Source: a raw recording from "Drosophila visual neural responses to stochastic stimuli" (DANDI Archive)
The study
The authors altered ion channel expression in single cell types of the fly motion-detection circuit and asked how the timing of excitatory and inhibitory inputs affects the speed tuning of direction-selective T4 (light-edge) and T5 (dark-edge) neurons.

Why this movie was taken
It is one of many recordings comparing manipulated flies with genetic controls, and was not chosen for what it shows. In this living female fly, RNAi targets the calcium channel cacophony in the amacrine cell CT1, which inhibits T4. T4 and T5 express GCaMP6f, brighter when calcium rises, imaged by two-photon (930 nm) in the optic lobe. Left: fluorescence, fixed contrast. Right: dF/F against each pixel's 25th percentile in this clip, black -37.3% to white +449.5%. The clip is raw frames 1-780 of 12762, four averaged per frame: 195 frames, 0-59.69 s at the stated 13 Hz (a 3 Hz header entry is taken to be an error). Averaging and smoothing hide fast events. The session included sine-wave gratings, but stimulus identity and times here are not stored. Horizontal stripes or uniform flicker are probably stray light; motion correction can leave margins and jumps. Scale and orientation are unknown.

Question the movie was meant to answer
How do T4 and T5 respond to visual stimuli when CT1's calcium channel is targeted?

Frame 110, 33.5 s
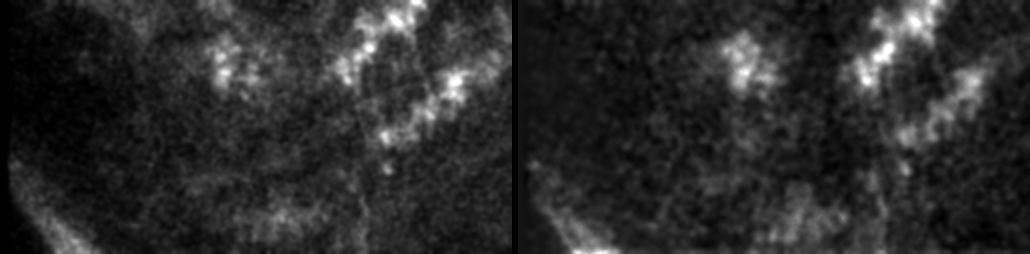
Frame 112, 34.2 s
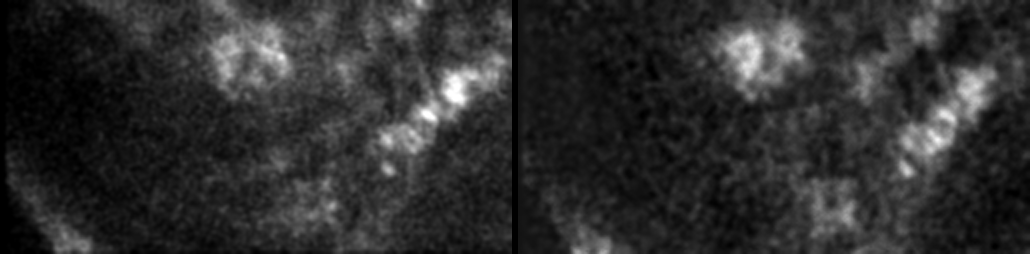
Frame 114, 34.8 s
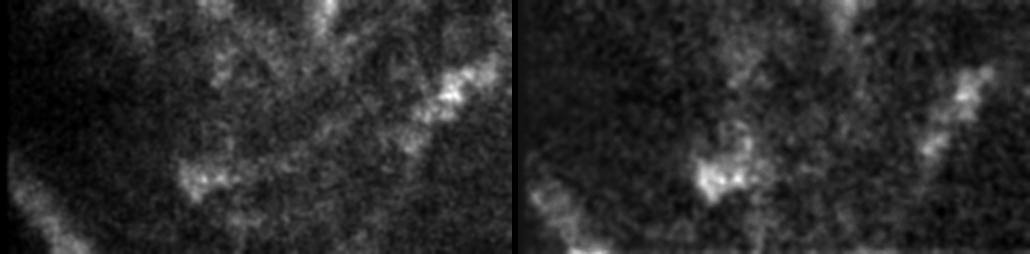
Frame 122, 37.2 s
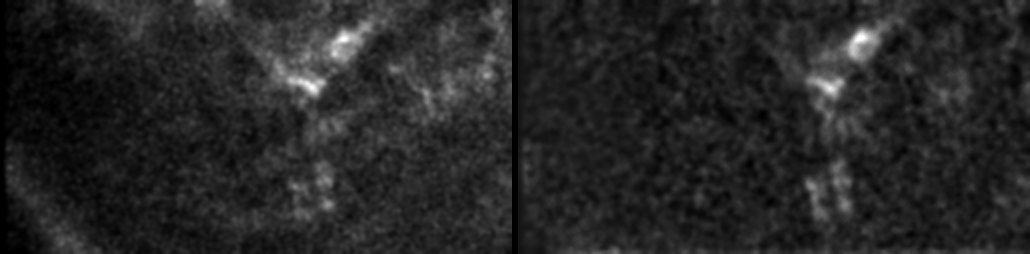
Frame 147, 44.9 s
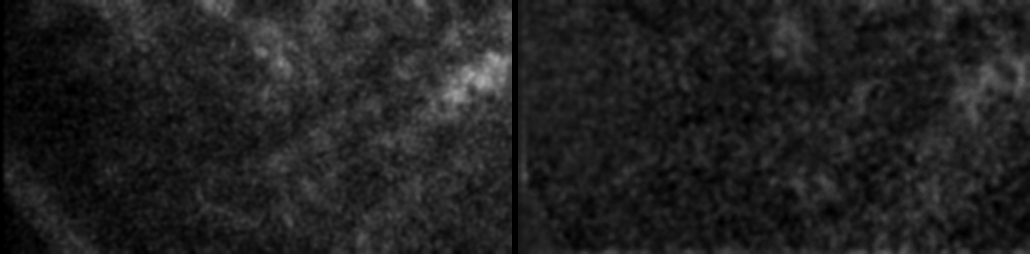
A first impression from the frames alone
The slow 'between-bout' activity recurs in overlapping tissue, just before each of the last two banded responses. Seen: T4/T5 processes in the dim neuropil are raised at about 28.3-32.3 s and again at 53.8-56.8 s. The 54.5-56.0 s cluster overlaps the 27.7-28.9 s spot, and tissue-edge sites are active in both episodes. Each episode fades within about a second of a banded response (33.2 and 57.5 s), so their ends are about 24-25 s apart, close to the band interval. The notes treat these episodes as fly-specific and possibly spontaneous because other flies were nearly silent. Known: GCaMP6f usually decays within about a second, so several seconds of signal implies continuing or repeated calcium entry. Inference: recurrence in place and phase suggests a slow or weak stimulus reaching these columns, or anticipatory or state-linked drive, rather than random firing. No such episode precedes 8.6 s, and there are only two repeats.

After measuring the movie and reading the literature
Motion-sensing neurons glow for seconds between stimuli
In one fly out of six, overlapping patches of motion-detecting nerve cells were active for three to five seconds in two of three periods when the screen was apparently dark and still; the first such period was silent, so a rhythm or anticipation cannot be claimed.

The tests this claim needs first: stimulus logs, eye or behaviour records, a calcium-insensitive reference and the remaining 12,000 raw frames are all unavailable. The available phase test is not significant (p = 0.087), and the first cycle goes against the claim.

T4 and T5 neurons should respond as an edge crosses their patch of visual field, then fall silent. All six flies follow nearly one timetable, with responses near 8-10, 33 and 57 s. Stray light suggests light edges that leave the screen bright and dark edges that leave it dark (inferred).

Within that, 2 of 3 dark holds in 1 of 6 movies contain a real rise: a dim neuropil patch and an edge knob reach roughly 0.6-1.4 dF/F at 27.7-32.9 and 54.2-57.5 s. The maps overlap only partly: r = 0.58, falling to 0.38 once general responsiveness is removed, and 3.8% of all window pairs reach the raw value. The first episode drifts sideways and recruits a lower site absent from the second. The strip also rises.

The phase claim fails. Bands at 57.5 s match those at 8.6 s rather than 33.2 s, yet the hold before 8.6 s is silent. Onsets lead the next response by about 5.5 and 3 s. What survives is that 2 of 2 episodes end near a light-edge onset, p about 0.02, tested after being noticed and 0.10 under a looser tolerance. Truncation by the edge response is possible, not shown.

A shared stimulus is unlikely: 0 of 5 other movies repeat the pair. Nor does genotype explain it: 1 of 3 CT1-RNAi flies shows it, and sustained bright-hold blobs occur in two controls. The same fly has a second site active in 2 of 2 bright holds.

Movement is not fully excluded. Episode 1 matches the mean image less well (0.765 v 0.842) and the signal correlates with bottom margin (rho -0.38), but episode 2 is well registered and focus is steady. Averaging could hide fast repeated events, and a one-minute excerpt could make two events look periodic.

My best account, about 55%, is non-evoked local activity of unknown cause in this fly. Retinal movement is the main rival; the nearest opened paper shows larger retinal movements in darkness and drive to tangential cells (PMC10103069), though weak responses without pattern. The source text could not be opened; its abstract does not mention this. What is left as new is a description of two events in one fly, so interest is low.

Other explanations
1) Retinal or eye movement sweeping a static boundary such as the screen rim across these columns (about 22%). For: lateral drift; larger retinal saccades in darkness (PMC10103069). Against: that study saw only weak opposite-sign HS/VS responses in dark or uniform light. Untested here.
2) State-linked drive (about 10%). For: fly-specific. Against: confined mostly to one region. Untested.
3) Focus or motion artefact (about 7%). For: episode 1 has a lower match to the mean image, and bottom margin correlates (rho -0.38). Against: episode 2 is well registered, focus proxy unchanged, right and middle tissue flat.
4) Slow or weak shared stimulus (about 5%). Against: 0 of 5 movies repeat both episodes; first hold silent. A stimulus visible only to this fly's imaged columns is not excluded.
5) Anticipation (about 1%). Against: first hold silent, leads of 3 to 5.5 s.
Slow dark-edge after-response is weakened because the site was near baseline before 27.4 s; other3's first-window signal may be that.

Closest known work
Nearest, PMC10103069 (opened at passages): spontaneous retinal movements, larger in darkness, and activation of HS/VS lobula-plate cells by small retinal movements. Same: motion circuits driven without stimulus motion. Differs: measured eye movement, tangential-cell recordings. Left as new: only a description of seconds-long, local T4/T5 calcium recurring in one fly.
PMC13211874 (opened at passages): blocking C2/C3 makes T4/T5 respond to full-field flashes. Same: lost inhibition disinhibits T4/T5. Differs: flash-evoked, other cells.
PMC8371135 (opened at passages): CT1, Tm2 and Tm9 carry ON information to T5; background only.
PMC9474608 (source; could not be opened).

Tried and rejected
Rejected: shared stimulus (0 of 5 others), anticipation (silent first hold), display scaling (raw and dF/F traces agree), slow GCaMP decay alone (signal plateaus or rises), a CT1-RNAi effect (1 of 3 flies). Weakened but not excluded: focus or movement.
PROCESSING. Four-frame averaging (0.31 s) and 1 px smoothing cannot create a 3-5 s event but can hide repeated fast events that look sustained. The 25th-percentile baseline can exaggerate size in dim tissue; the raw panel shows the same rises. A single plane cannot tell activity from an axial shift without a reference. The excerpt is 780 of 12762 raw frames, so the apparent recurrence and phase could be a product of selecting one minute.
COULD NOT RUN: alignment to stimulus logs, eye or behaviour tracking, calcium-insensitive reference, rest of the recording.

